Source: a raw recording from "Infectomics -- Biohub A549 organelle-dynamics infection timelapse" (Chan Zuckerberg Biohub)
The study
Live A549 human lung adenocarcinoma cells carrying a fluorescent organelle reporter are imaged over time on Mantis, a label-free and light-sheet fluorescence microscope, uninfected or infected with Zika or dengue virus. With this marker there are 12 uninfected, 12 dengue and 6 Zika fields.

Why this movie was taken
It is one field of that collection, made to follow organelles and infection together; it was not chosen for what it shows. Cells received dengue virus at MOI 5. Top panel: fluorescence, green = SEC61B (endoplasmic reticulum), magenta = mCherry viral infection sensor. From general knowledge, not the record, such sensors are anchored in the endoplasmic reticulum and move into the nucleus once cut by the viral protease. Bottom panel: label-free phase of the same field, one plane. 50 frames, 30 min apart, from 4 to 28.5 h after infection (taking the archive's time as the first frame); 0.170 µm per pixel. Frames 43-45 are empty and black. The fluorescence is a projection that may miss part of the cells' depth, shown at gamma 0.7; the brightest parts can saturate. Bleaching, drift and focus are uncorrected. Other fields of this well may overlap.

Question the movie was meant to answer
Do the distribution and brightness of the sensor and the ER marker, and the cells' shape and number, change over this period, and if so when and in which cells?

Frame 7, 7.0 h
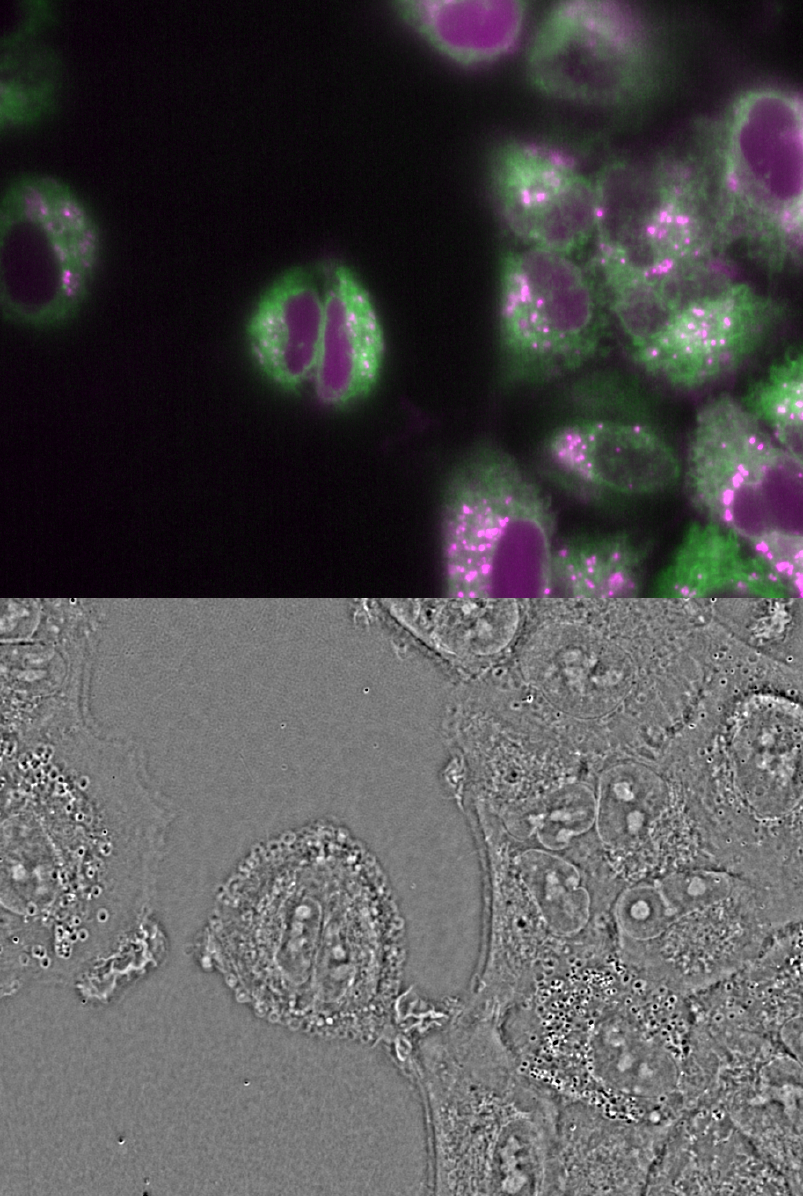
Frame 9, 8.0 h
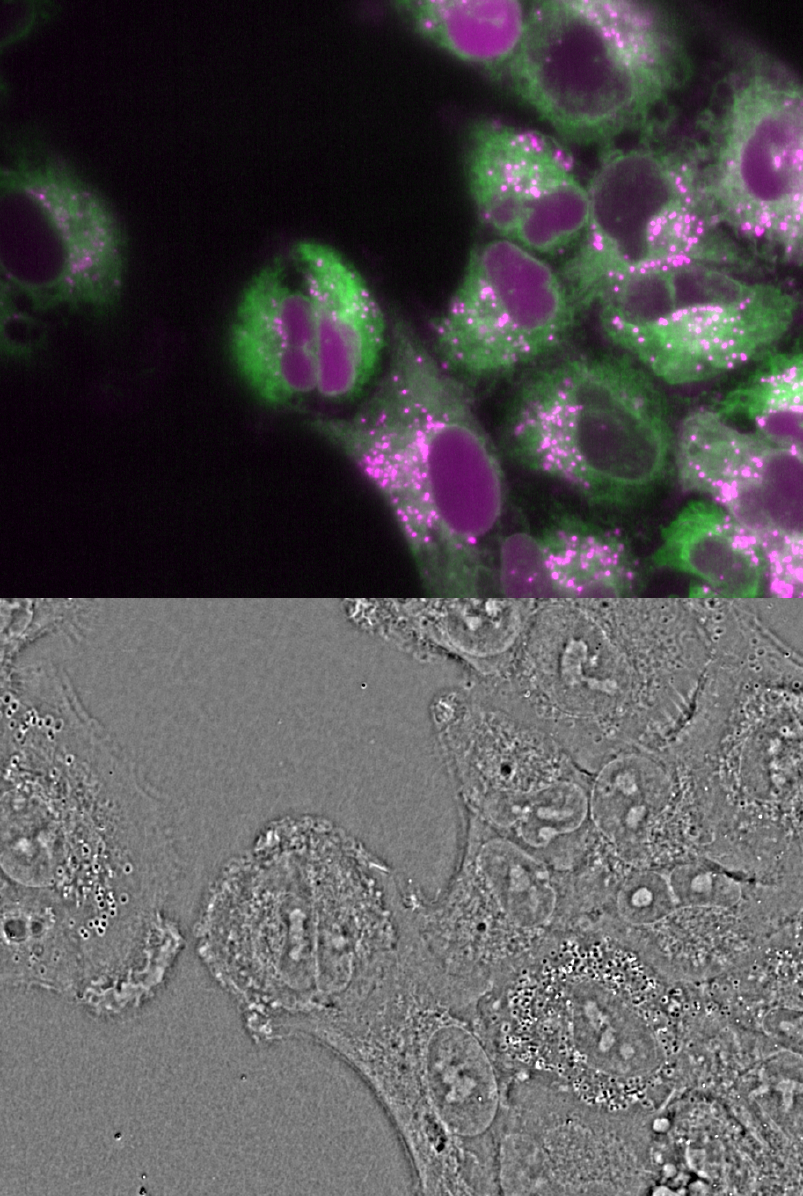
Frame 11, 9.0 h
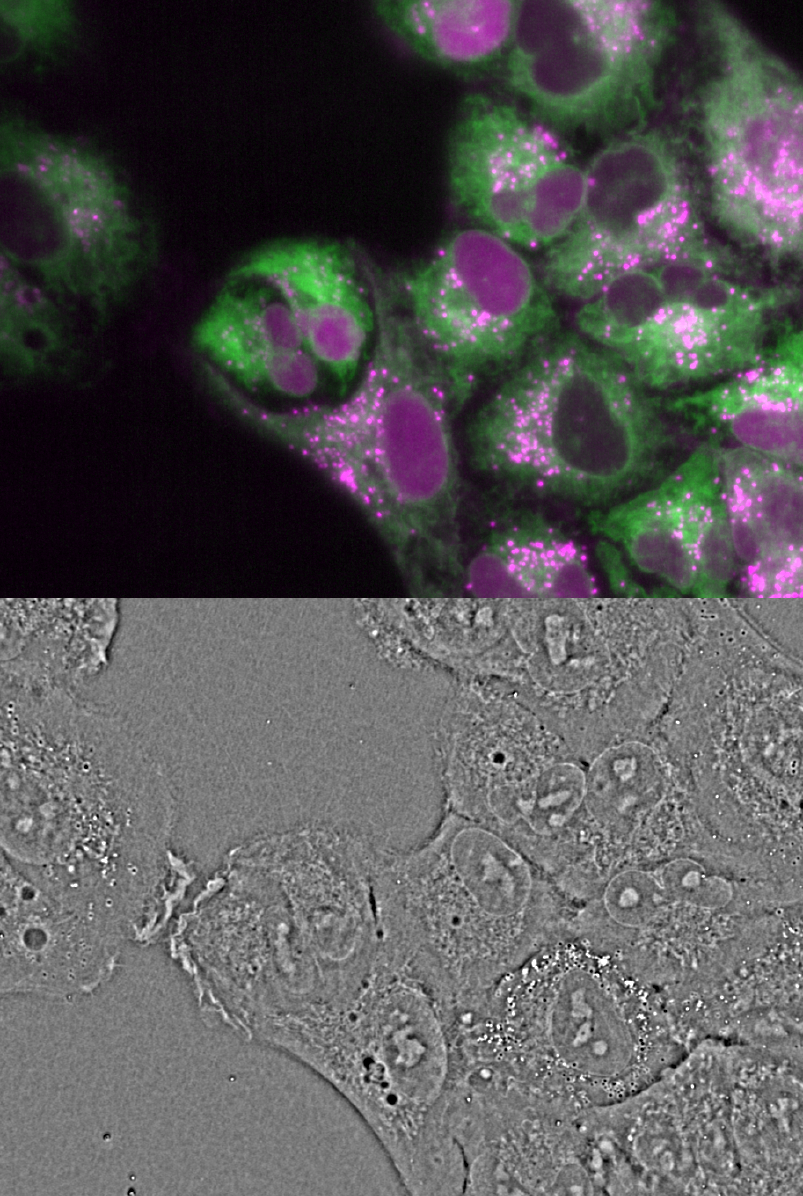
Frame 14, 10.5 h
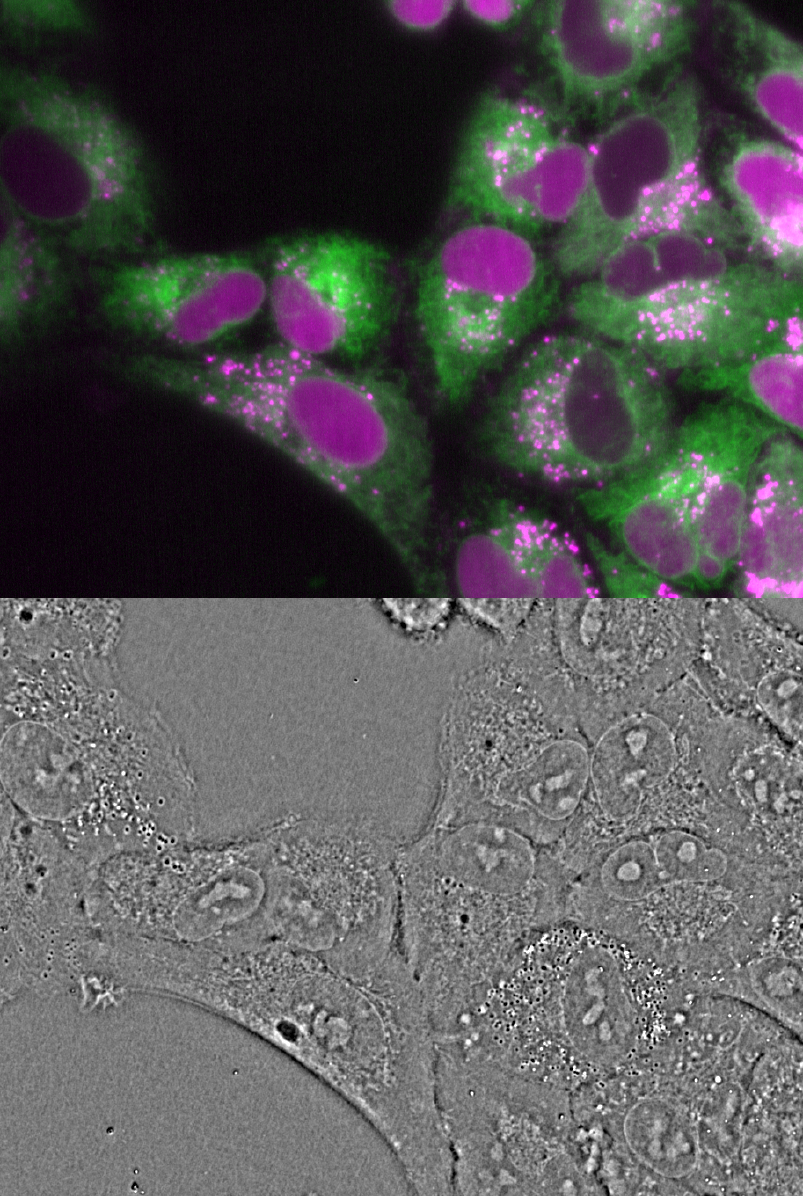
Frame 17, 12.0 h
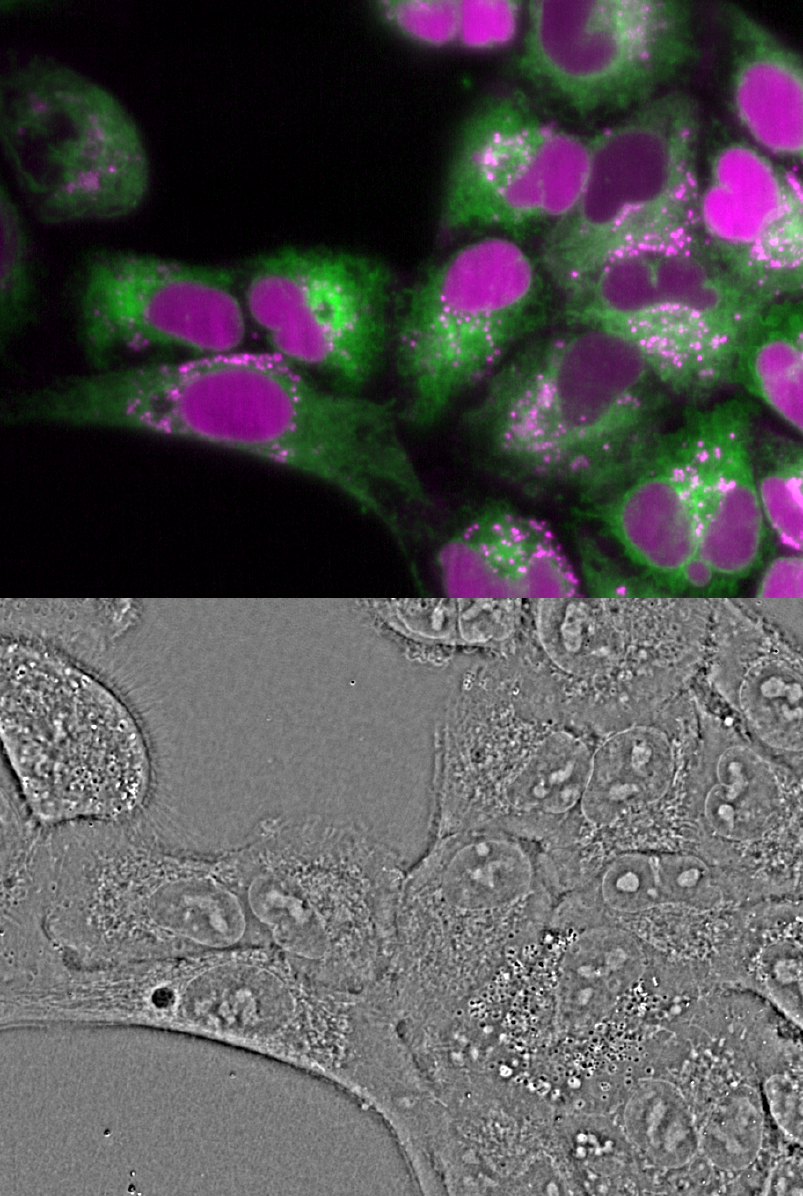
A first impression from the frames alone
Sensor activation runs from free or edge cells to interior cells, hours apart at the same MOI. Frames: mCherry fills nuclei of the gap pair, the bridging cell and the left-edge island cell by about 7 to 8.5 h. The central granule-rich cell and its two upper neighbours stay dark to about 10 h and fill around 12 to 16 h. Knowledge: local crowding and edge position can change virus uptake and cell state. Inference: spread edge cells may take up more virus or translate it earlier, so delay reflects position rather than random delivery. With few cells, sensor level, cell cycle and chance are confounded with position.

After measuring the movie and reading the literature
Edge cells often show dengue sensor first, not always
In one patch of dengue-infected lung cells, 6 of 7 cells near open space but 0 of 5 deeper cells had switched on the infection sensor by 10.5 hours by one measure, yet one of the most isolated cells was among the last and two other fields of the same well show only a weak, unproven tendency in the same direction.

The general claim is not established: in two other fields of the same well the edge trend misses significance in field-stratified tests with all cells under all five ratio recipes tried (P 0.063-0.225), and it is absent when onset is timed by absolute brightness or by doubling of a cell's own start. What could decide the mechanism, viral RNA or uptake per cell, was not imaged.

What is seen is still clear in the movie itself. The sensor starts as ER haze and cytoplasmic puncta and later fills nuclei; uninfected nuclei stay dark throughout, with a nucleus/cytoplasm ratio no higher than 0.77 in 18 sampled nuclei. All eight named cells follow the reader's order: gap, bridging and left-edge cells cross a ratio of 2 at 8-10.5 h, the granule-rich cell and its neighbours at 13.5-15 h. Over all tracked cells here, 6 of 7 near open space but 0 of 5 deeper ones cross by 10.5 h. The correlation with edge distance is 0.82, and 0.84 after starting sensor level is allowed for.

The exceptions matter. The far-left cell, with about half its surroundings empty, is among the last at 14.5-15.5 h. A sensor-bright cell scored as interior passes the absolute threshold at 6 h, though not the ratio. The gap pair look like sisters just divided, so they are not independent.

In the other two fields 8 of 11 edge and 3 of 11 interior cells are early (p 0.086). The direction is the same under every ratio recipe, but one field carries most of it. Across 34 cells, starting sensor level predicts absolute onset (-0.68) while edge distance does not (0.09), so nuclei judged by brightness partly report reporter expression.

The data processing could contribute. A projection that may miss depth mixes cytoplasm into nuclei, and edge cells in the main field already have higher ratios at 4-6.5 h (-0.64), which favours early crossing. It is unlikely to make nuclei fill, since uninfected ones do not, but it could inflate the edge-interior difference.

My reading, at about 45%, is a modest positional bias on large asynchrony; chance arrangement of cells is close behind. The causal idea, greater uptake or earlier translation in spread edge cells, is untested.

The record has no paper. The nearest paper opened, PMC3259109, found edge-or-centre position among determinants of dengue signal at an endpoint; PMC9640912 timed a similar live sensor from about 8 h. New would be position against onset time in live cells, from one field of one well.

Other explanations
1. Random asynchrony, with the neat order due to which cells lie where, the reader's choice and my hand choice: about 35%. For: own-baseline and absolute timing show no edge trend in 2 of 2 other fields; L; 8 of 11 v 3 of 11 is p 0.086. Against: consistent positive direction of the ratio.
2. Optical bias of the ratio with position: about 15%. For: in the main field edge cells start with a higher nucleus/cytoplasm ratio at 4-6.5 h (R0 v edge distance -0.64, p 0.024), so they need less to cross a threshold; sizes of the effect change with ring recipe; cell thickness and projection can mix cytoplasm into nuclei. The high start could also be real early activation. Against: doubling of own baseline still follows edge distance in the main field (0.75, p 0.005).
3. Starting sensor level alone: under 5% for the ratio, but important for eye-judged brightness: it predicts absolute onset over 34 cells (-0.68, p<0.001; edge 0.09, p 0.62) and not ratio onset in the main field (0.20, p 0.53).
4. Recent division: minor. G1 and G2 look like just-divided sisters at 4 h, so are not independent. E1, E2 and Br are early without a division seen earlier in the movie.

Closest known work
Nearest opened: PMC3259109, Huh7.5 dengue and HCV screens. Edge/centre position gives 20% of population-context variance for dengue, cell size 33%; it says Snijder et al. found edge-or-middle location the main factor for dengue, in HeLa. Same: dengue and position in the cell island. Different: endpoint virus signal in a knockdown screen; no onset time; direction for position not stated in the passages read. Snijder et al. was not found or opened.
PMC9640912 (opened): ER-anchored NLS protease reporter, live dengue-infected U2OS; translocation from about 8 h, half-maximum about 14 h, none in mock. Same: sensor principle and timing. Different: cell line; no position analysis in the passages read.
PMC5826272 (not opened, abstract): extreme cell-to-cell heterogeneity of dengue and Zika RNA by sequencing; no spatial data in the abstract.
Left as new: only position against onset time in live A549 cells, supported in one field.

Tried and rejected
A ratio over all ring pixels was dropped because empty gap lowers the cytoplasm value of edge cells and can make an edge effect; ER-rich pixels replaced it. The first free-area mask failed on noisy frames and was replaced. Half-rise to plateau was not relied on (saturation, divisions, displaced frames). Overlap between fields by template matching was uninformative because its positive control on adjacent frames failed (0.16); by eye the fields show different cells. My first draft leaned too far to a null: it gave correlations without edge/interior counts, and a check shows those lean to the edge claim. Cannot be run here: viral RNA or uptake, spread area per cell, whole-island edges beyond the frame, the other sensor fields, another well. Many correlated tests, uncorrected; the 20 µm and 10.5 h cuts were set after seeing the data.

